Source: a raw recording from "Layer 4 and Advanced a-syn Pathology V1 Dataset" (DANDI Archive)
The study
Alpha-synuclein preformed fibrils, which seed Lewy-like aggregates, were injected into mouse primary visual cortex (V1). Neuronal calcium was then imaged in vivo, in layer 4 at 3-6 months after injection and, in another mouse line, at 11-13 months.

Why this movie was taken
It is one of many runs collected to follow V1 activity over time; nobody chose it for what it shows. It is a spontaneous activity run in a live Scnn1a-Cre:GCaMP8s mouse, 3 months after injection; the file does not say whether fibrils or control were given. Two-photon imaging of one plane. GCaMP8s, mainly in layer 4 excitatory neurons, brightens when they fire; it does not label aggregates. Left: fluorescence, fixed contrast. Right: dF/F, same field, against each pixel's 30th percentile in this clip, 0% black to +147% white, so steady brightness is removed; fine speckle is noise and embossed edges are tissue motion. Raw frames 1410-2009 of 3000 at 10 Hz, averaged in fours (0.4 s per frame), 0-59.6 s; brief events are blurred. Frames were rigidly aligned (up to 6 px) and smoothed; bleaching is uncorrected. Scale not recorded; view may be rotated or mirrored.

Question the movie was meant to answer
What spontaneous activity, if any, do the labelled V1 neurons show, and how is it distributed across cells and time?

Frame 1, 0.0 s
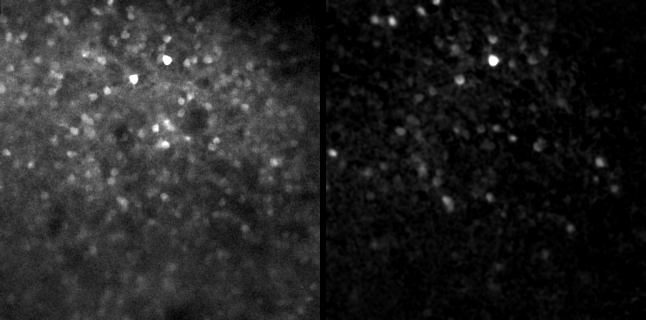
The labelled cells are mainly layer 4 excitatory neurons of mouse V1, which normally receive visual input from the thalamus, amplify it through recurrent connections under the control of unlabelled inhibitory cells, and pass it on to layer 2/3. When one fires, voltage-gated channels admit calcium, which binds GCaMP8s and brightens the soma; the signal then fades as calcium is pumped out and buffered, so it reports recent spiking rather than single spikes. This run asks which neurons fire without a programmed stimulus, and whether alone or together. Alpha-synuclein seeding could alter that by disturbing synapses, but the treatment is unknown and aggregates are not labelled.

The network is already active, but sparsely and unevenly. One neuron is so far above its own baseline that it fills the dF/F display range, roughly a couple of dozen scattered somata are moderately raised, and most remain near baseline. A neighbour of the most active cell is about as bright in raw fluorescence but clearly less raised, at about 90% above its baseline, and the bright central cluster is hardly raised, so much of their brightness is steady, probably from high expression or sustained calcium. Dark gaps between somata are probably blood vessels. One frame cannot tell whether these transients are rising or decaying from earlier firing.

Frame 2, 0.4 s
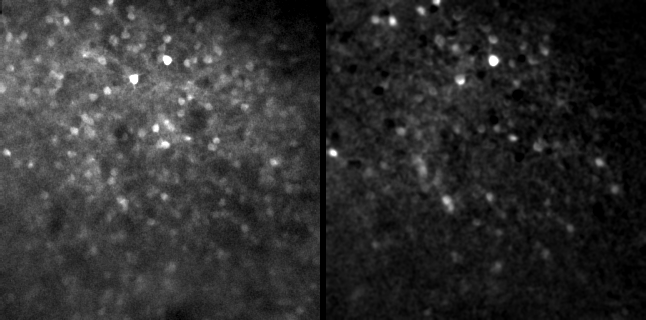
Activity is rising across the network. The most active neuron keeps its high calcium, and several moderately raised cells climb further, including the neuron at the far left edge and the bright neighbour of the most active cell. The number of somata more than 50% above baseline roughly doubles, from about 11 to 22 of 136 followed, and the diffuse haze between cells gains about 13%. Such a shared rise would be expected if many layer 4 neurons, together with their out-of-focus dendrites and axons, received more input or recurrent drive at once.

Scattered somata stand out as dark spots, but they are not being silenced at this step. Most resting cells gain a little raw fluorescence, and fewer lie below their own baseline than at 0.0 s; they look darker mainly because the haze around them has risen. Those that are below baseline were so already, probably because the tissue sat slightly off its usual plane from the start of the clip. This is a modest shared upswing in a minority of cells, not an all-inclusive population burst.

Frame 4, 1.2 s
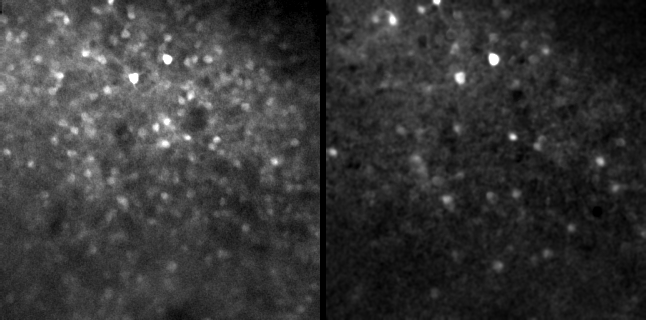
The shared upswing reaches its height. The haze is about 25% above baseline across the whole field, and some two dozen or more of the 136 somata followed exceed 50% dF/F, so a sizeable minority of cells and the surrounding dendrites and axons carry raised calcium together. The tissue also changes plane between 0.8 and 1.2 s, bringing somata that had been dark since 0.0 s back to their usual brightness, so part of the increase in individual cells at this step is better focus.

The cell at the left edge dims over the same step. Its earlier brightening came while the plane was steady, so it was probably renewed firing; its fall could combine calcium clearance with the plane change.

The most active neuron stays at the top of the display range throughout, so its elevated calcium is real and probably maintained by repeated spiking. Its bright neighbour rose to its highest level at 0.8 s and remains well above its starting level, which makes added spiking plausible. Most neurons still stay close to baseline, so this is a partial, shared rise rather than a full population burst.

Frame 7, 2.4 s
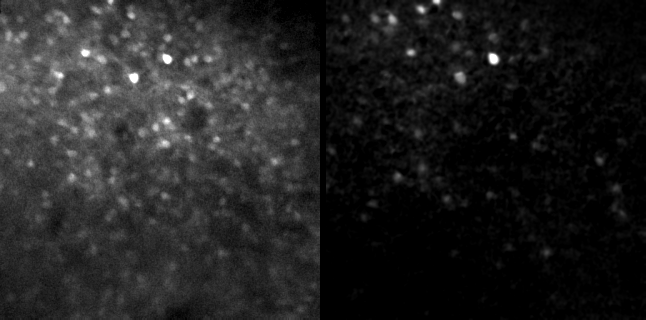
The shared upswing is subsiding while a few neurons keep firing or start. The haze, mostly out-of-focus dendrites and axons, falls from about 25% above baseline to about 3%, and many moderately raised somata fade with it, as expected when synaptic and spiking activity across the network slackens. The plane wavers over the same period, so individual changes need caution; bleaching is too slow.

Against this decline, a soma to the left of the bright pair jumps between 1.6 and 2.0 s, in raw fluorescence too, and stays raised at 2.4 s, as expected from a fresh spike burst. A cell close to the most active neuron rises at 2.0 s but falls steeply by 2.4 s; its rise coincides with a momentary plane excursion shared by other somata, so it may be focus rather than a brief discharge. The most active neuron remains high, while its neighbour declines step by step from 1.2 s, consistent with less spiking and ongoing calcium clearance. Firing in the leading cells is therefore staggered as the shared rise ends.

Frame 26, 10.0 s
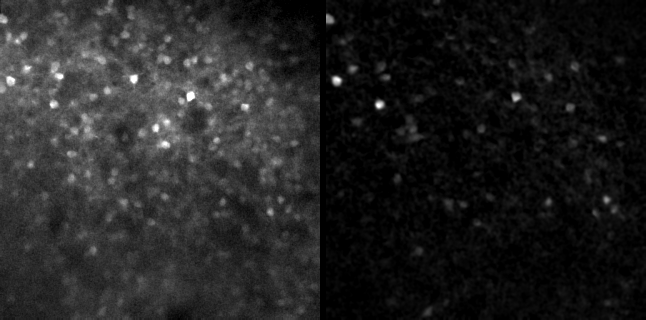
Activity passes from one small set of neurons to another while the network stays sparse. The previously most active neuron declines from about 3.6 s and is near baseline by 10.0 s. GCaMP8s normally decays in well under a few seconds, so its spiking probably tapered off rather than stopping at once. The soma left of the bright pair fades sooner, by 3.6 to 4.8 s, as a shorter discharge would.

Others take over. A neuron beside the central dark gap is rising from about 4.0 s, jumps to a peak at 5.6 to 6.0 s, dips near 7 s and stays raised. At 5.6 s several lower cells and a left-edge cell also brighten strongly, while the haze climbs from slightly below baseline at 4.8 s to about 13% above it and falls again by 6.4 s. This brief shared rise suggests common drive to a subset of cells, although a small plane change near 5.2 s could add to it. Two cells on the left then climb gradually to high levels at 10.0 s, suggesting repeated spiking. Raw fluorescence supports the main changes, and their different time courses do not fit one displacement.

Only a minority of cells join the 5.6 s rise, so it is not a full population burst. The bright neighbour nears baseline yet stays bright in raw fluorescence, confirming largely steady signal.

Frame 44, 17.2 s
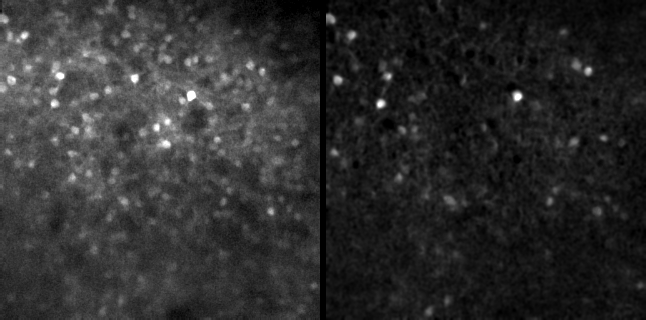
Individual neurons fire again at their own times, and then a wider set brightens together. The neuron beside the central dark gap loses calcium until about 13.6 s, then rises by 15.6 s and stays high, so a fresh spike burst probably followed its earlier episode. One left-hand cell remains strongly raised throughout, which needs continued spiking because GCaMP8s clears much faster. Its companion peaks again at 15.6 to 16.0 s before falling back, while a nearby soma rises by 14.8 s and then partly falls. At the upper right, one cell peaks near 15.6 s and its neighbour jumps at 17.2 s, a staggered sequence that does not show one drove the other.

The haze dips across the whole field at 12.4 s for one frame and recovers by 13.2 s. At 17.2 s it jumps by about 20% in a single step, and some 16 of 136 followed somata are more than 50% above baseline. A few somata look dark against this haze, but resting somata gain raw fluorescence too, and the tissue stays in place, so this is not a depth shift. A shared rise of calcium in dendrites, axons and a subset of somata is more likely; V1 neuropil signals in layer 2/3 are coherent over hundreds of micrometres [PMC5519560]. So abrupt and uniform a step leaves room for some change in detected light.

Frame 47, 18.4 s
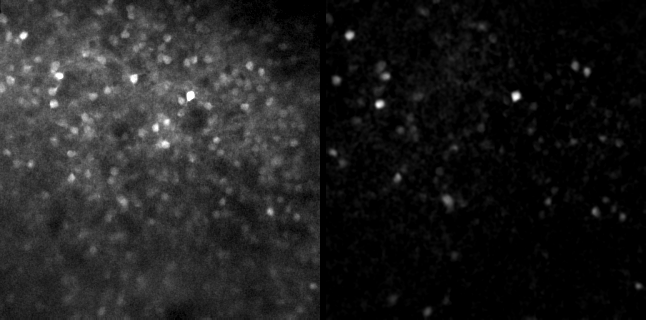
The shared rise of 17.2 s subsides while its leading neurons hold their calcium. The haze stays high at 17.6 s, then falls to baseline by 18.4 s across the whole field, and resting somata lose the same small gain with it, as would follow if activity in dendrites and axons faded after a brief network-wide upswing. The cell pattern does not change, so the tissue has not moved appreciably.

The neuron beside the central dark gap and the strongly raised left-hand cell stay high through both the rise and the fall, so their signals probably reflect continued spiking rather than the field-wide change.

The upper-left neuron brightens through 18.0 s, beyond the field-wide peak and while the haze is already falling, which makes added spiking likely. The later-rising cell of the upper-right pair fades toward its neighbour's level, as expected when firing slackens. Only a minority of neurons took part, so the rise was partial rather than a full population burst.

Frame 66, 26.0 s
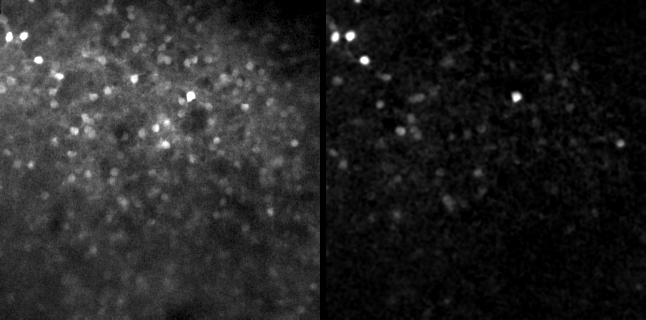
Activity is becoming more concentrated in one local group of neurons while earlier participants drop out. The upper-left neuron keeps its high calcium, and two close neighbours join it: the one below and to its right is raised at 23.6 s and very bright by 24.4 s, when the one at the field edge also jumps. Both stay high at 26.0 s and brighten strongly in raw fluorescence while most somata do not, so spike bursts are far likelier than a depth shift. Shared input or recurrent excitation could recruit neighbours this way, but so could chance; one episode cannot decide.

The strongly raised left-hand cell holds until 22.4 s, then falls sharply by 23.6 s, so its long discharge probably slackened. The neuron beside the central dark gap remains high. A right-hand cell rises, dips and rises again, suggesting separate bursts, while the upper-right pair and several lower-right cells fade. The haze and most raised cells dim together for one frame at 18.8 s and recover by 19.2 s, a field-wide dip too brief and uniform to be these cells falling silent one by one. Otherwise the haze fluctuates without a population burst.

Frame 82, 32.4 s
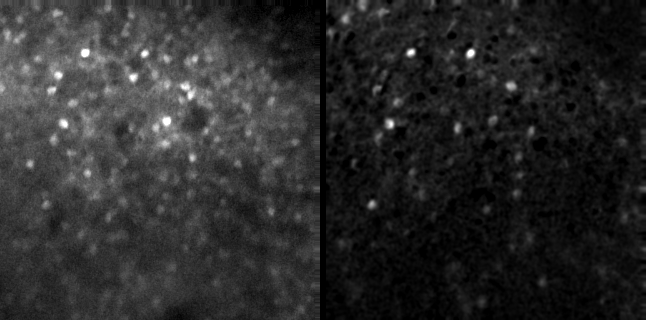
Activity leaves the upper-left trio and reappears in a scattered new set of neurons. The trio holds high calcium at 27.2 s, then declines in overlapping steps while the plane is steady: the two nearest the edge have dimmed by 28.0 s, and the third has lost most of its signal by 29.2 s. This shared ending makes common drive somewhat more plausible, without excluding chance. The neuron beside the central dark gap also slackens, and its immediate neighbour is raised from 29.2 s.

At 29.2 s the tissue settles into a slightly different plane and stays there, and several distant somata brighten in that one step, among them an upper-field neuron, two left-hand cells and the cell beside the gap. Their shared onset is therefore weak evidence of synchronous firing. Over the next two seconds, in the new plane, the upper-field neuron holds its high level, a second upper-field neuron climbs to a peak by 30.8 s, and the left-hand cells keep rising, all in raw fluorescence too, so separate spike bursts are likely.

A larger movement begins by 32.0 s: the tissue shifts sideways, many resting somata blur or darken, and the haze rises at 32.4 s. The leading bursts came before it, but the small rises new at 32.0 to 32.4 s, including the central cluster's, are not safely spiking.

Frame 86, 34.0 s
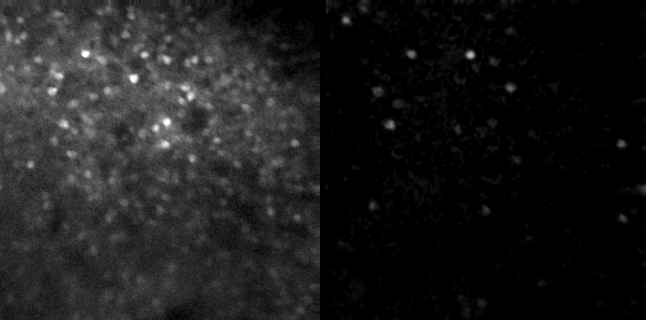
The tissue stays displaced through 33.6 s and then moves back, so most of this interval's changes mix movement with firing. At 34.0 s the somata regain their usual appearance just as the haze falls below its own baseline across the whole field, likelier to come from the shift back than from network silencing. The central cluster's small rise fades too, supporting the earlier caution about reading it as spiking.

Two neurons near the right edge brighten at 32.8 to 33.2 s, in raw fluorescence too, but they do so while the tissue is displaced and lose more than half their signal on its return. A short spike burst is possible, yet a change of focus would look the same. A left-hand cell stands out at 32.8 to 33.2 s and fades from 33.6 s, and an elongated soma beside the smaller dark gap does the same; both are conspicuous only while the tissue is displaced, so they may simply have come into focus.

The upper-field pair, already bright before the movement, lose much of their signal by 34.0 s, the left-hand member more than the other, probably from weaker spiking together with the shift. Activity remains sparse, without a population burst.

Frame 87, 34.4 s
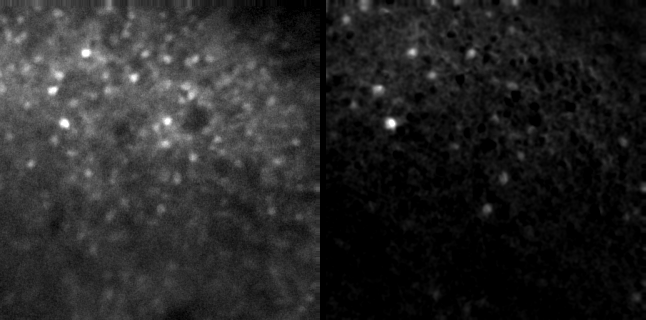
The tissue has apparently shifted in depth again, so its return at 34.0 s was only momentary, and most of this step's change is not spiking. Many resting somata turn dark together, especially in the upper and right parts of the field, while the haze between them rises, the same signature as during the 32 to 33.6 s displacement. The bright member of the central pair also fades in raw fluorescence, as would a cell slipping partly out of plane.

One left-hand neuron, already raised, brightens strongly against this loss, in raw fluorescence too. A fresh spike burst is the likelier reading, although its timing means that better focus could contribute. The raised cell above it gains less and is more ambiguous, as are two fainter somata that newly stand out.

The right-edge neurons had already lost more than half of their signal when the tissue returned, and they and the upper-field neuron fade only slightly further here, so their decline spans the movement and cannot be dated as the end of firing. The haze rise does not establish a population burst.

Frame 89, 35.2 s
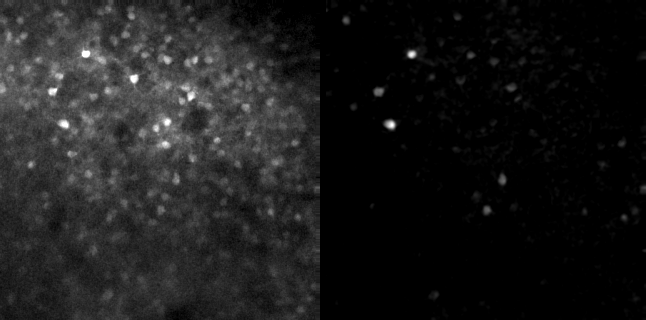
The tissue apparently settles back toward its earlier plane, leaving a few neurons whose raised calcium outlasts the movement. Dark somata mostly recover by 34.8 s and many resting cells regain sharp raw fluorescence by 35.2 s, while the haze falls across the field. Silencing would not restore cells this way.

The strongly raised left-hand neuron stays high through the return, so its jump at 34.4 s now looks more like a real spike burst than better focus. An upper-left neuron brightens at 34.8 s and holds at 35.2 s as the haze drops, so renewed spiking is probable, although its rise overlaps the return. Two cells below the centre stay modestly raised throughout, consistent with continued low-rate firing.

Two fainter upper somata fade, probably through displacement or calcium clearance. The right-edge neurons do not regain their strong signals, so their brightening at 33.2 s was either a short burst now over or an effect of the displaced plane. Activity remains sparse, without a population burst.

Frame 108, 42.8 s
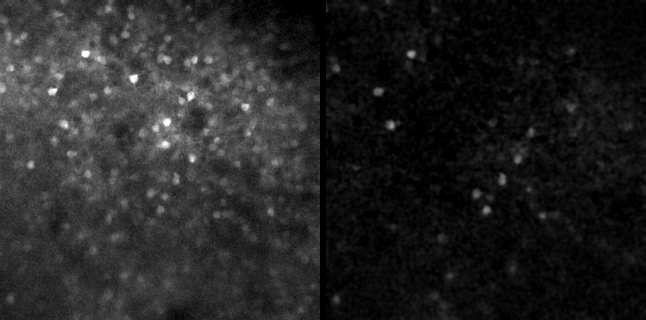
Activity builds in a loose local group below and beside the central dark gap, whose neurons join one after another. Two were already raised at 35.2 s. A third appears by 37.2 s and peaks around 38.8 to 40.4 s, a fourth is clear by 39.2 s, and a fifth beside the gap strengthens through 41.6 s. Several brighten in raw fluorescence too, the plane is steady, and such staggered rises fit separate spike bursts. Shared input or recurrent excitation could recruit them, but their order does not show that one drives the next.

The strongly raised left-hand neuron stays mostly high until 41.6 s, then falls by 42.8 s, so its long discharge probably slackened. The cell above it nearly fades by 40.4 s and rises again by 42.8 s, suggesting renewed spiking.

From 35.6 to 37.2 s the whole field dims by up to about 20%, haze and resting somata almost in proportion, and recovers by 37.6 s. The cells stay sharp and in place, so displacement is not the cause. Either background calcium fell across the network or less light was detected; the uniform scaling favours the second without proving it. The left-hand neuron climbs from 36.8 s within this dip, so its spiking continued. The haze rises briefly at 38.8 to 39.2 s without a convincing population burst.

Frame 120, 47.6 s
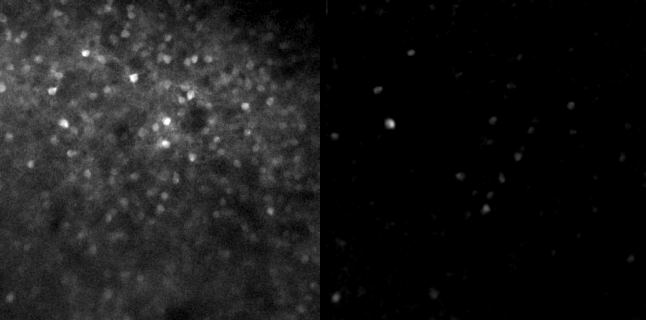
The local group below the central dark gap loses its calcium gradually from 43.6 s, so its neurons probably slacken after their staggered recruitment, while other cells fire on their own schedules. A right-hand neuron jumps at 43.2 s, in raw fluorescence too, has fallen sharply by 44.4 s and rises again more weakly at 45.6 s, as two bursts of unequal strength would. A lower-right cell peaks at 43.6 s and fades more slowly. The upper-left neuron stays high until 46.8 s, and two fainter central cells emerge around 45.2 s.

The haze falls slightly below baseline from 46.0 s and lowest at 47.6 s, when most raised cells are dim together. The cells remain in place and in focus, so this is a field-wide signal drop rather than displacement, and it may exaggerate the apparent quieting. Against that loss, the left-hand neuron that had slackened at 42.8 s climbs from 46.8 s and becomes the strongest cell, brighter in raw fluorescence too. Renewed spiking is therefore likely, and this neuron appears to fire in repeated episodes. There is no population burst.

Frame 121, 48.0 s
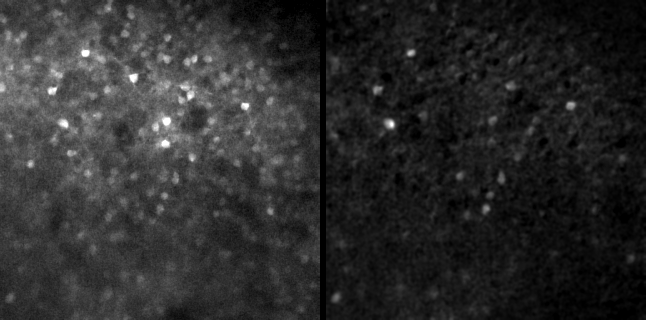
The field-wide signal drop at 47.6 s ends abruptly, so the network had not fallen silent. In one 0.4 s step the haze rises by about a quarter everywhere, and nearly all resting somata gain about 20% in raw fluorescence. Some look dark in dF/F only because the haze around them has risen more. The tissue has not moved: the same cells stay sharp and in place. A shared rise of calcium in dendrites, axons and somata, in and out of focus, is therefore likelier than a depth shift, especially as the contrast of individual cells grows much less than the haze. So uniform a step may also include some change in detected light.

The left-hand neuron remains the strongest cell through both the drop and the rise, which supports its renewed spiking. The two raised cells above it brighten well beyond the field-wide gain, as does the right-hand neuron that had fired at 43.2 s, and a cell close beside the central dark gap appears from near baseline. Further spike bursts in these cells are plausible, joined by the wider upswing, although most somata show only the small common rise.

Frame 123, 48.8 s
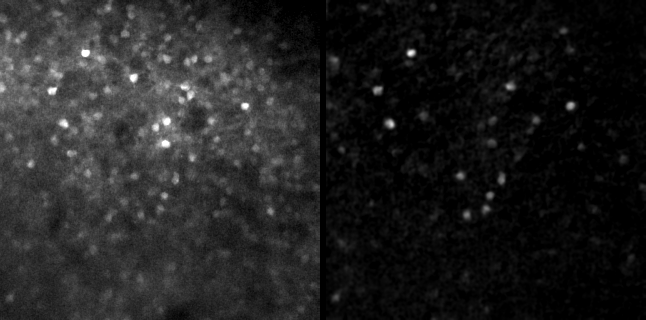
Several distant neurons raise their calcium together, so a modest, loosely shared upswing in firing is likely, though far short of a population burst. By 48.4 s the upper-left neuron, the right-hand neuron and several cells in the group below the central dark gap have brightened further, although the haze has stopped rising, so their gains are not just the field-wide step of 48.0 s.

By 48.8 s the haze has fallen back to a few per cent above baseline while the cells stay in focus. Most of the raised neurons remain bright through this loss, which favours real spiking, and the upper-field neuron above the dark gap also stands out more clearly. The right-hand neuron dips, perhaps from calcium clearance. The left-hand neuron stays high but weakens from its 48.0 s level, so its firing may be slackening as others gain. Common input or a change of brain state could raise scattered cells and neuropil together, but neither is recorded here.

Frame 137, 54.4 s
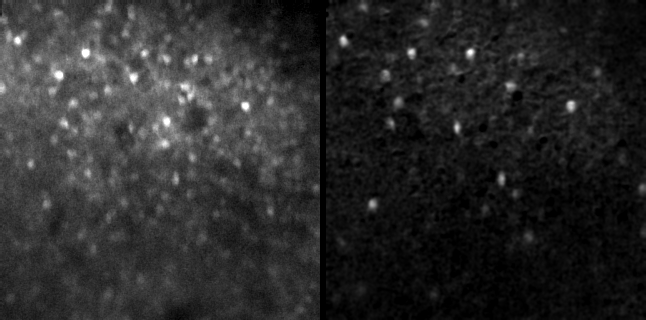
The loosely shared upswing of 48.8 s dissolves, and neurons then fire again at separate times. The cell between the upper-left and left-hand neurons loses nearly all its signal by 50.4 s. The left-hand neuron fades more slowly, and most of the group below the central dark gap declines by 53.6 s, as expected when spiking slackens. The haze nearly vanishes at 50.4 to 50.8 s but returns by 51.2 s without a plane change, so that momentary drop exaggerates the quieting.

Fresh bursts are clearest before the final frame. The right-hand neuron strengthens from 52.4 to 53.6 s. A cell near the upper-left edge is raised by 52.8 s, and the upper-left neuron, nearly faded at 52.4 s, rebounds by 53.6 s, when one in the lower group rises again. Small plane changes at 52.4 to 54.0 s could add to these rises.

At 54.4 s the haze rises and some resting somata fade as the cell pattern itself changes, so here the tissue really is moving out of plane. An upper neuron's strong jump, also seen in raw fluorescence, may be spiking, but this and other new rises, including the elongated soma beside the smaller dark gap, are ambiguous. No population burst is established.

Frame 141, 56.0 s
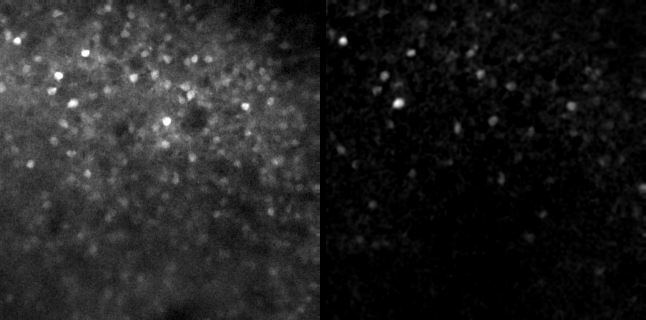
The tissue moves farther out of plane to 55.2 s and only partly comes back by 56.0 s, so few of the new signals can be credited to firing with confidence. Resting somata are dimmest at 55.2 s and largely recover by 56.0 s, while the haze falls, first in the lower field, but the cell pattern still differs from that before the movement.

One left-hand neuron, modestly raised at 54.4 s, climbs through 55.6 s and stays strong at 56.0 s, in raw fluorescence too. A spike burst would explain this, but the climb follows the displacement step for step, and the same soma stood out during the displacement at 32.8 to 33.2 s, so part of it may be a cell entering the plane. The cell near the upper-left edge remains high throughout and was raised before the movement, which makes continued spiking more secure.

The upper neuron that jumped at 54.4 s peaks at 54.8 s, then fades stepwise. A brief burst followed by calcium clearance fits, but displacement remains possible. A nearby soma peaks at 55.2 s and keeps a weaker signal, which is similarly ambiguous. The right-hand neuron and several lower cells lose calcium signal, partly perhaps through slackening firing. No population burst follows.

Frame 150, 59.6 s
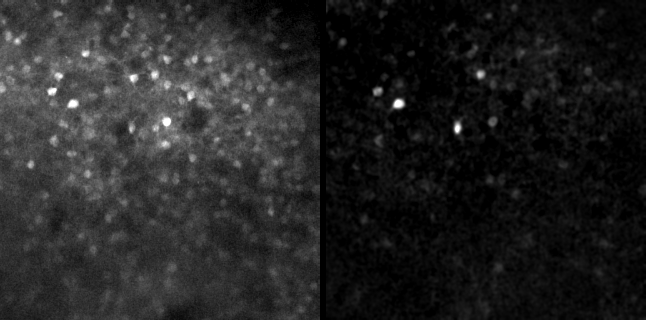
Firing shifts once more within a small set of neurons, and two cells rise strongly while the tissue is steady. It slips briefly again at 56.4 s, then settles by about 57 s in a plane slightly different from before 54 s and stays there. The left-hand neuron that was strong at 56.0 s loses calcium signal through 57.6 s, then jumps by 58.4 s and stays high, so a spike burst is likely. An elongated soma beside the smaller dark gap, only modestly raised until 57.6 s, jumps at 58.0 s and keeps brightening to 59.2 s. Both brighten in raw fluorescence while the haze is low and the plane no longer changes, so movement cannot explain them. Their similar timing could reflect shared input or chance.

A neighbouring left-hand cell is raised by 57.2 s, peaks at 58.4 s and has weakened by 59.2 s, a briefer discharge, while an upper cell climbs gradually to 59.2 s. The upper-left neuron peaks near 56.4 s and fades, as do the cell near the upper-left edge and the right-hand neuron. The haze recovers slightly from 58.8 s without a new depth shift. The clip thus ends with sparse, episodic, mostly staggered activity and no full population burst; without known treatment, this cannot be attributed to alpha-synuclein.

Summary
Layer 4 excitatory neurons of V1 normally combine thalamic input with recurrent excitation, under inhibitory control. Their spikes admit calcium, which GCaMP8s reports. Here they fired sparsely, with the active set changing repeatedly. One neuron was strongly active from 0 s and declined from about 3.6 s. By 17.2 s others had taken over, including one beside the central dark gap that rose twice. An upper-left trio was active together around 24.4–27.2 s, then faded in overlapping steps. Scattered cells followed around 29–34 s, a loose local group joined stepwise from about 35 to 42 s, and several distant cells rose together at 48.0–48.8 s. At 58.0–58.4 s a left-hand neuron and an elongated soma rose strongly.

Two kinds of field-wide change overlay this. At 0.4–2.0, 5.2–6.0, 17.2–17.6 and 48.0–48.4 s the haze rose by 13–26%, most clearly at 17.2 and 48.0 s with resting somata gaining too and the cells staying in place, so a partial, shared calcium upswing is likely. At about 32–33.6, 34.4, 54.4–55.6 and 56.4 s the tissue itself moved, with a smaller lasting plane change at 29.2 s, so new signals then are poor evidence of firing. A uniform dimming of up to 20% at 35.6–37.2 s was neither movement nor clearly neural.

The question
The movie answers this partly. Spontaneous activity is clear: individual somata brighten in both raw fluorescence and dF/F while most stay near baseline. It is unevenly distributed, with a few cells raised for seconds or in repeated episodes, and the leading cells differ between 0.0, 17.2, 34.0, 48.0 and 59.6 s. Large transients are mostly staggered, but smaller rises coincide more often than time-shifted controls predict: with movement periods removed, up to 8 of 136 followed somata rise in one 0.4 s frame. There is thus weak shared modulation, strongest near 1.2, 17.2 and 48.0 s, without a full population burst. Averaging, plane changes, field-wide brightness changes, neuropil haze and the within-clip baseline prevent reliable spike rates or exact synchrony estimates. The treatment is unknown, so nothing here can be attributed to alpha-synuclein.

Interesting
1. Some neurons stay raised for many seconds; one left-hand cell lasted from about 10 to 22.4 s, while the plane was steady. Continued spiking is likely, but slow calcium clearance could contribute (moderate confidence). Cell-attached recording during faster imaging would separate them.

2. Neighbours sometimes become active together, as in the upper-left trio and the group below the central dark gap. Shared input or recurrent coupling is possible, but so is chance (low confidence): over this clip, the nearest pairs were not more correlated than pairs with shuffled positions. Repeating that over the whole run and more fields would test clustering; single-cell optogenetic stimulation would test coupling.

3. The haze upswings at 17.2 and 48.0 s come without tissue movement and with scattered cells brightening. Shared synaptic drive is plausible, since V1 neuropil in layer 2/3 is coherent over hundreds of micrometres [PMC5519560], but the haze here jumps more abruptly than in three other runs of this dataset, so changing light detection could contribute (low to moderate confidence). Running need not explain them: in layers 2/3 and 4, excitatory cells responded little to locomotion in darkness [PMC5030095]. The test is to record running, pupil size and a calcium-insensitive marker, and ask whether the marker stays flat while the haze jumps.

